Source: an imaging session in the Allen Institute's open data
# Motor cortex asked to split in two: a shared rhythm, a few loud cells and no clear learning

In the usual version of this brain–computer interface task, a mouse earns water by driving one cortical neuron. This mouse had a stranger problem. Fifty-seven cells in its motor cortex were dealt alternately into two groups, like cards. One group pulled a water spout closer and the other counted against it. To drink, the mouse had to make one arbitrary half of the cells outshine the other.

The halves stayed together. Both rode on a large, unexpected rhythm of about 0.6 cycles per second. Water usually came when one of a few bright cells burst, with considerable help from measurement noise. The mouse's own anticipatory licks often recruited a cell that counted against it. Success was no higher after 40 minutes than at the start, although drift in the image may have hidden a real gain.

## The circuit and the task

The cells were excitatory neurons of layer 2/3 in primary motor cortex, 125 µm deep, in a seven-month-old male mouse. They made the calcium indicator GCaMP6s, which brightens when a neuron fires, and were imaged about 19 times per second. Neurons in this layer excite one another, share local inhibition and receive input from the thalamus and other cortical areas. Neighbours therefore have many reasons to be active together.

The control signal was the summed brightness of 29 "plus" cells minus that of 28 "minus" cells. Each cell was weighted by how bright it had been in an 80-second calibration period. A sound began each trial, and the spout stepped forward whenever the signal exceeded a threshold, faster for larger signals. Nine steps, about 6 mm, within ten seconds allowed the mouse to lick for water. Licks registered only on contact, so any made while the spout was out of reach went unseen.

The control rule was recovered from the apparatus's own output. Replaying the recorded activity through it reproduces the outcome of 96% of trials, so replays can also show what different activity would have earned. The mouse ran 295 trials in 53 minutes. The threshold was lowered after trial 227, and numbers below refer to those first 227 trials unless stated otherwise.

Earlier work sets two expectations. Mice controlling a single layer 2/3 neuron improve within tens of trials, and the change in activity is confined to few cells (Daie and colleagues, 2026, preprint). Monkeys controlling a population adapt within a session if the required pattern respects the neurons' existing correlations, but need days if it does not (Sadtler and colleagues, 2014; Oby and colleagues, 2019).

## 1. The two groups rose and fell together

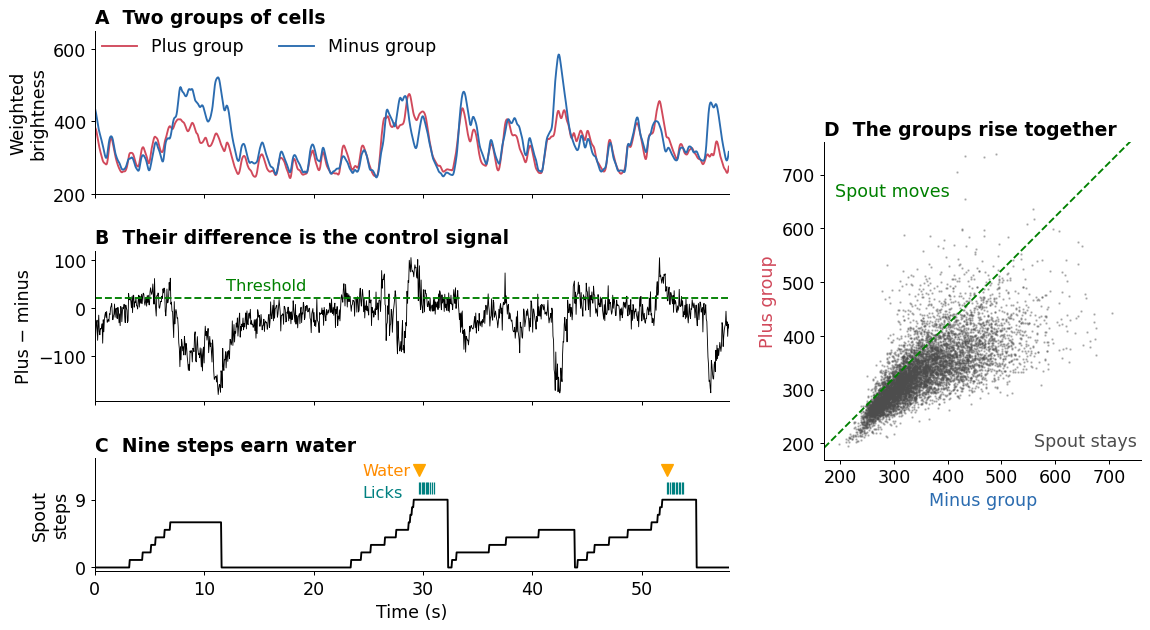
The plus and minus groups tracked each other with a correlation of 0.70 (panels A and D). Of all cell pairs, 95% were positively correlated. The typical correlation was 0.18 for partners in the same group and 0.18 for opponents. Only 3 of 1,596 pairs fell below −0.1. The circuit had no ready-made push and pull that matched the task, and the difference between the groups had only 19% of the variance of their sum.

Practice did not loosen this coupling. The correlation between groups was 0.71 during calibration, then 0.70, 0.68 and 0.74 in successive thirds of the task.

Much of what any two cells shared was a field-wide fluctuation, called here the shared signal and measured as the median change in brightness across cells. It probably comes largely from neuropil, the mesh of axons and dendrites whose light mixes with that of each cell body. With it removed, the typical pair was uncorrelated, but the two groups still correlated at 0.2–0.5, depending on how it is removed. The likely reason is that several of the most active cells, some in each group, receive common input. Their firing is less tightly bound than the raw light suggests, yet they show no sign of taking turns.

## 2. A slow rhythm paced the cells' bursts

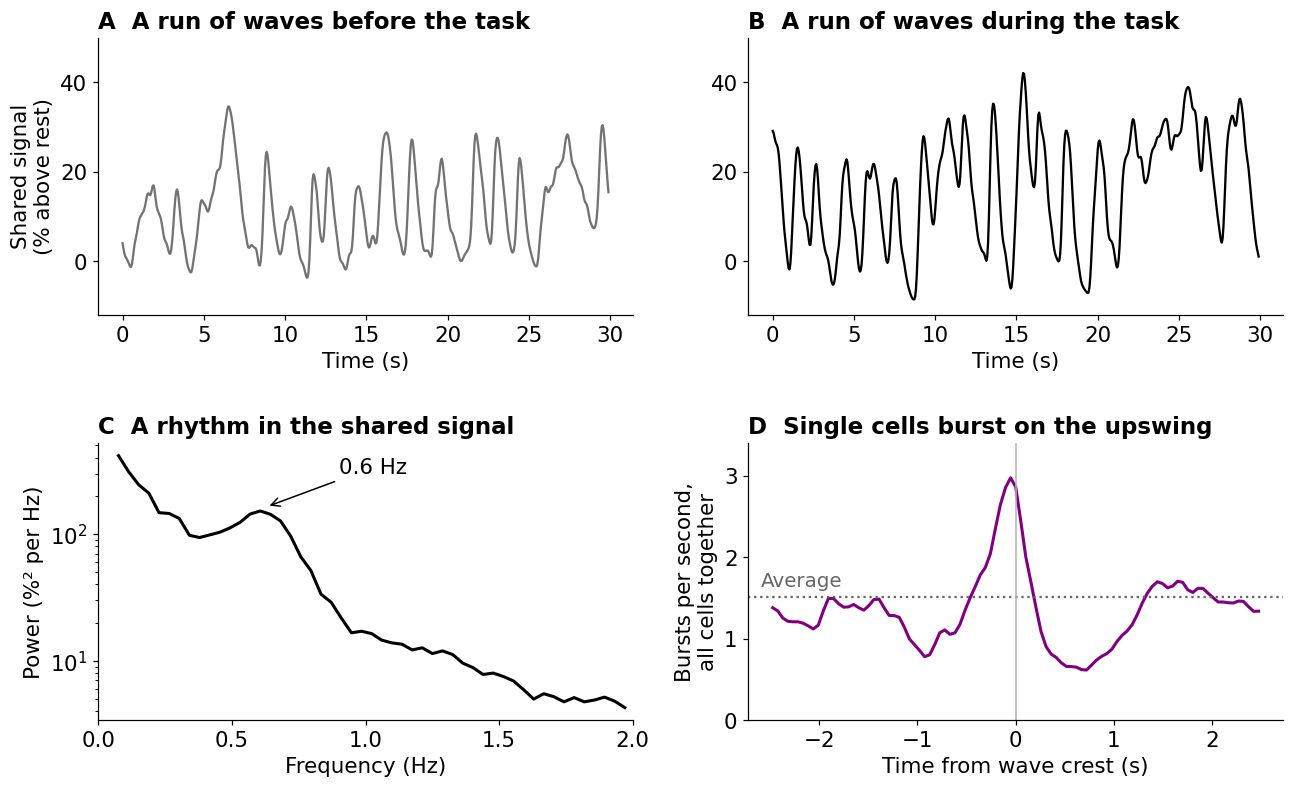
The shared signal came in waves, 1,190 of them in 42 minutes. A typical wave rose by 23% of resting brightness, lasted 0.7 seconds at half height and followed the previous one by 1.75 seconds. Runs of regular waves produced a spectral peak at 0.6 Hz (panels B and C).

The waves did not need the task. In a 99-second period beforehand, with cues but no water and an almost motionless spout, there were 44 waves of similar size, 20%, and spacing, 1.9 seconds (panel A). The pattern of which cells were correlated with which also carried over in part from that period into the task (r = 0.54).

Individual neurons followed the rhythm. A burst here means a rise in a cell's own signal, beyond the shared one, of at least its whole resting brightness within 0.4 seconds. The population produced about 3 bursts per second just before a crest and 0.6 per second in the following trough, a fivefold swing (panel D). Of 34 cells with enough bursts to judge, 26 were locked to the rhythm of the other cells. Recruitment was nonetheless sparse, averaging 1.7 bursts among 57 cells in the 0.7 seconds around a crest.

Movement of the image is an unlikely source. All 57 cells brightened nearly in step, whereas a shifting image should brighten some and dim others. Sideways brain motion, sampled about once a second, did not follow individual waves (correlations of 0.1 or less), though it did follow slower changes in activity and in the rhythm's strength.

The waves probably reflect pulses of common synaptic drive, each tipping a few cells into firing. Their origin is a guess. They could be a slow oscillation of quiet wakefulness, which would fit their weakening when the mouse licked, or accompany a repeated movement that went unrecorded. Related indicator mouse lines can also show epileptiform events at 0.1–0.5 Hz, prominently in motor and frontal cortex (Steinmetz and colleagues, 2017). Those events are stereotyped, whereas these waves varied widely in size. But they too may appear mainly in neuropil and spare many cells, so only electrical recording could exclude them.

Whatever its source, the rhythm did little for the mouse. It dominated the sum of the two groups (r = 0.92 at the rhythm's frequencies) and nearly cancelled in their difference (r = −0.10).

## 3. A few cells, helped by noise, decided the outcome

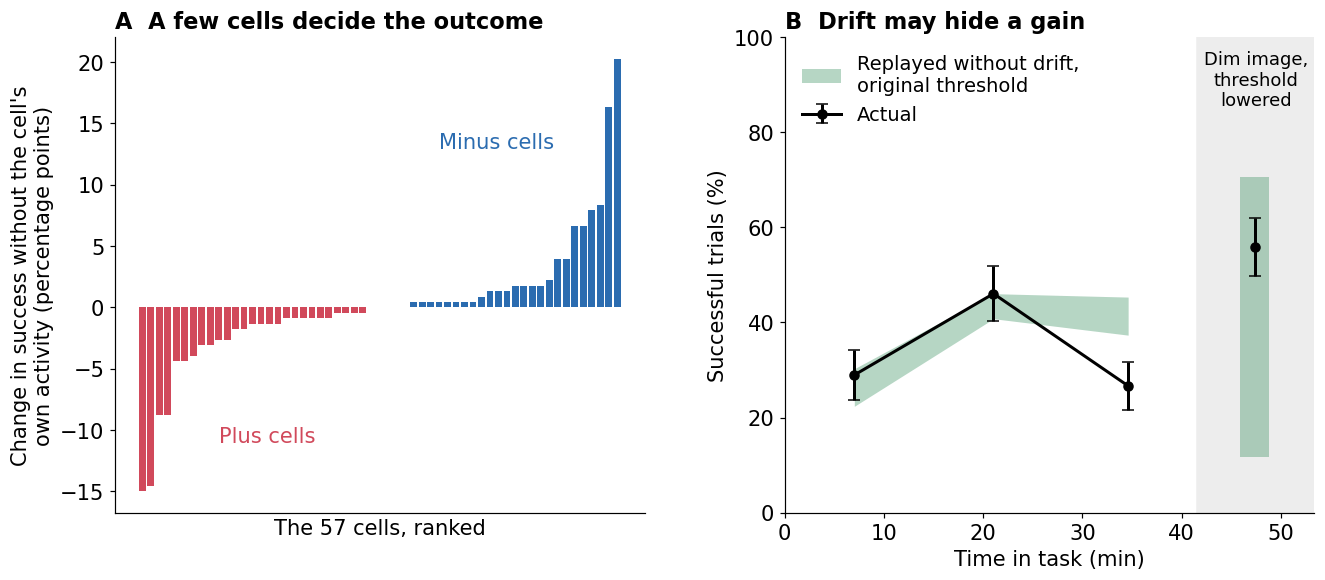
Although 57 cells were connected to the spout, six accounted for 90% of the variance of the control signal, fast noise aside. Four of the six were minus cells. In the last second before a success, two plus cells supplied 36% and 30% of the signal's rise above its average. They acted almost independently of each other (r = 0.10). One gave large bursts fewer than twice a minute, the biggest reaching more than ten times its resting brightness. The minus group as a whole did not fall during that second. Successes were thus mostly the work of single cells, with no coordinated seesaw between the groups.

Replays that erase a cell's own activity, leaving its resting and shared light, show how uneven the influence was (panel A). Erasing the three most helpful plus cells cut replayed success from 36% to 3%. Erasing four dominant minus cells raised it to 84%. For about 40 of the 57 cells, the change was less than three percentage points. Firing rates in cortex are known to be very unequal, and weighting by brightness magnified the inequality here: with equal weights, the top six cells would have carried 76% of the variance.

Noise mattered too. The resting signal lay close enough to threshold that flicker from one image to the next could carry it across. For 55% of the spout's steps, the signal in the surrounding moments averaged below threshold, and smoothing away the flicker cut replayed success to 11%. Flicker alone was not enough, however. At its resting size it won under 1% of replayed trials, although the quietest stretches of real activity, joined end to end, won 10–15%.

The spout could therefore creep forward while the cells were nearly quiet, and stall whenever a bright minus cell burst. Yet the feedback still followed the brain: about 95% of steps came when the surrounding signal was above its median. Noise turned a sharp threshold into a gradual one.

## 4. Success rose and fell back, and drift may hide a gain

The mouse succeeded on 77 of 227 trials, or 34%. Across thirds, success went from 29% to 46% and back to 27% (panel B above). The middle peak was larger than chance would readily give (p = 0.02), but there was no overall trend (p = 0.83). Successes did not get faster, taking a median of 5.8 seconds in the first third and 6.8 in the last. From first to last third, the typical plus cell's activity fell by 6% and the typical minus cell's by 5%.

Reward also left no detectable short-term mark on the cell that had earned it. The plus cell that contributed most to a success was no more active in the following half minute than in the preceding one (p = 0.81).

One result points the other way. From about 25 minutes on, shortly before success fell back, the cells' resting brightness drifted unevenly, in a direction that handicapped the plus group. With that drift removed, most of the middle rise persists. Replayed success climbs from 22–30% in the first third to 37–45% in the last, depending on how the drift is removed. Compared with random divisions of the same cells, that gain ranges from significant to unconvincing (p = 0.01 to 0.11). Among the influential cells, one plus cell became about 45% more active and two minus cells about 40% less. Sparse learning would look like this, but so would a slow change of focus.

Success reached 56% in the final 68 trials, which says little about learning either way. The image had dimmed by about 30% and the experimenter had lowered the threshold. At the new threshold, the first 50 trials of the task would have won 88%. At the old one, the final trials would have won 7% as recorded, but anywhere from 12% to 71% with the dimming allowed for.

The lack of clear improvement resembles the monkey result, but it does not show that the correlations were the obstacle. Existing activity already won more than a quarter of early trials, and driving a single bright plus cell would have been enough. The drifting image is another candidate, and so is a blurred threshold that let the spout advance without any burst.

## 5. The start cue did not launch an attempt

A circuit that had mastered the task should produce its useful pattern after the cue. This one did not. Ten-second windows shifted to arbitrary times would have earned water 37% of the time, against 36% for the real windows. The shared signal was unchanged in the half second after the cue, and no cell brightened reliably in that time. Trials filled most of the session, so the mouse had little reason to time its efforts.

A small crest did appear 1.0–1.7 seconds after the cue, and it depended on the previous trial. The shared signal averaged 22% above rest when the mouse had just been rewarded and 18% when it had just failed (p = 0.004). This brought no clear benefit: success was 38% after a success and 32% after a failure (p = 0.46).

After a success, the cue usually came about three seconds after water. The late crest may therefore be the rhythm restarting after drinking, or a reaction to the spout withdrawing, rather than a memory of the outcome.

## 6. Anticipatory licking recruited the wrong cell

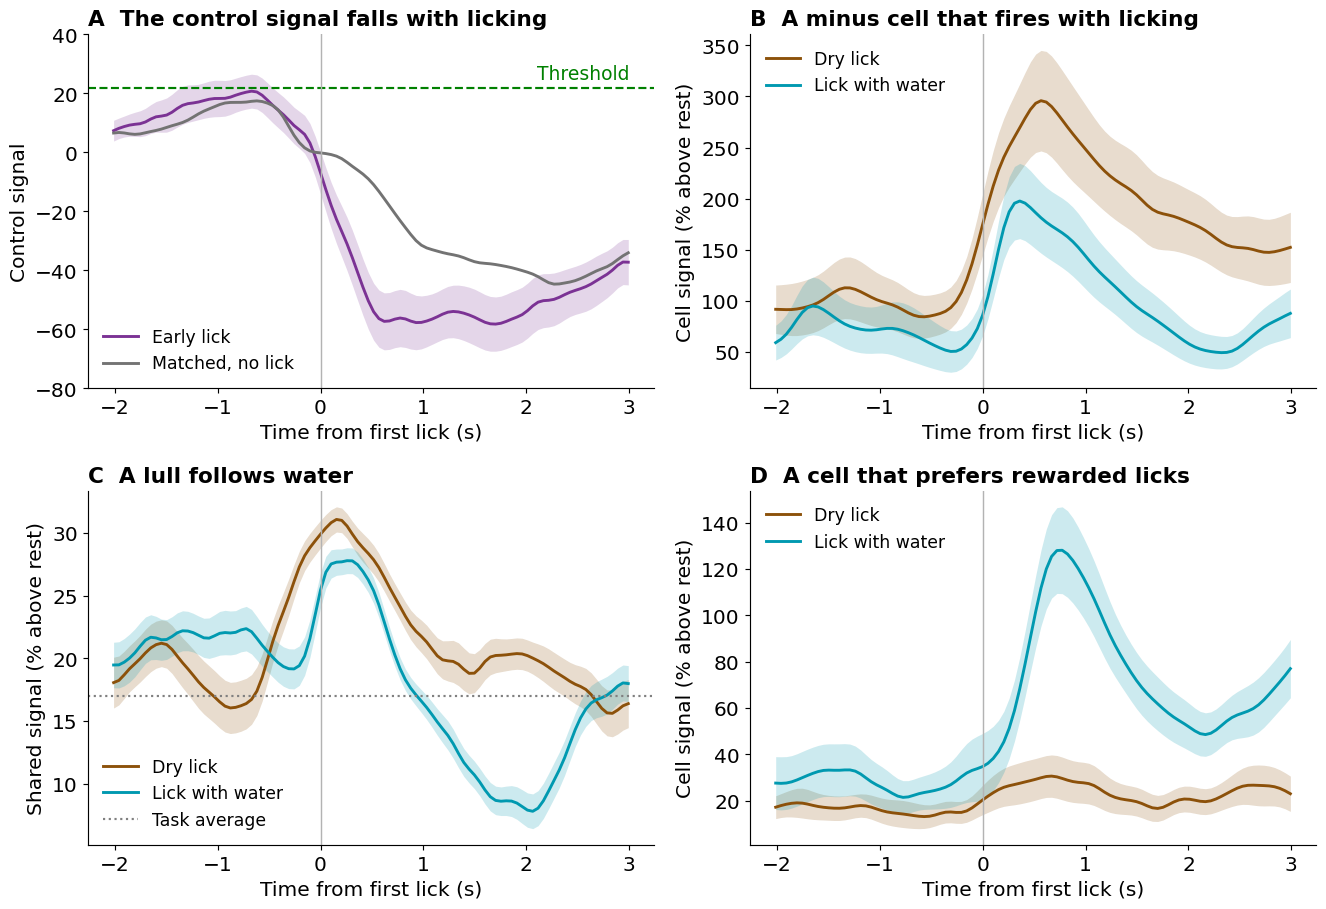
On 62 trials the mouse licked the spout before water was available, usually when it had made seven or eight of its nine steps and had come within easy reach. On 87% of these trials the control signal then fell (panel A). One minus cell supplied 44% of the average fall, bursting on just over half of these occasions. It began to brighten around the moment of tongue contact and peaked 0.6 seconds later, at about four times its resting brightness on dry licks (panel B). A plus cell also fired with licking, but offset only a small part of the loss.

Some of this fall is the ordinary decay of a signal that has just been high. Even so, the signal spent 14% of the next two seconds above threshold, compared with 21% at lick-free moments matched for spout position, time in the trial and recent signal (p = 0.0002). The cost in water was uncertain, with 50% of these trials succeeding against 59% of the matched ones (p = 0.07).

The minus cell responded to rewarded licks as well, and its response to early licks did not shrink over the session. It probably carries a signal about licking or an accompanying movement. If so, the loop contained an accidental brake. The mouse licked at the approaching spout, the lick often came with a burst in this cell, and the burst slowed the spout. The cell kept this role even though it worked against the mouse.

## 7. Water briefly excited three cells, then brought a lull

The start of licking excited the circuit whether or not water came. Bursts rose from an average of 1.5 per second to 3.8 around a rewarded first lick and 3.3 around a dry one. At reward, 40 of the 57 cells were brighter than usual, but only 15 were so beyond the shared signal. Some of those 15 were still glowing from the bursts that had just won the trial.

The two kinds of lick then diverged. Three cells responded much more to rewarded than to dry licks, peaking about 0.8 seconds after contact, in the midst of drinking (panel D shows one). Eight cells leaned the other way, several only slightly.

A lull followed, during which the three cells also faded. Between 1.2 and 2.2 seconds after water, as drinking wound down, the shared signal sank to 10% above rest, well under its task average of 17% (panel C). After dry licks it stayed at 20%. Bursts fell to 0.9 per second after water, against 1.6 after dry licks. The slow rhythm lost about 40% of its amplitude during drinking and had recovered by the next trial. It also lost about a quarter after dry licks, so its weakening did not require water.

One plausible reading is that this patch of cortex is engaged by starting a movement and less needed once brainstem circuits take over rhythmic drinking. The three cells might signal water itself. However, the mouse made about twice as many licks in the first second when rewarded, and the spout was closer, so they could equally reflect a different movement.

## What this session can and cannot say

These are hand-picked cells from one mouse on one day, and its earlier experience with this rule is unknown. Two of the 57 outlines appear to overlap, and omitting them leaves the coupling between groups unchanged. No video, pupil measurements or cell positions were available, so the roles of body movement, arousal and distance remain open. Erasing a cell's activity in a replay is arithmetic and does not show what silencing it would do.

Within those limits, the session shows that connecting many neurons to a device need not produce population control. Most of the activity that these cells had in common was subtracted away. What remained belonged largely to a handful of neurons, which went on bursting with the slow rhythm and with licking much as they had at the start.

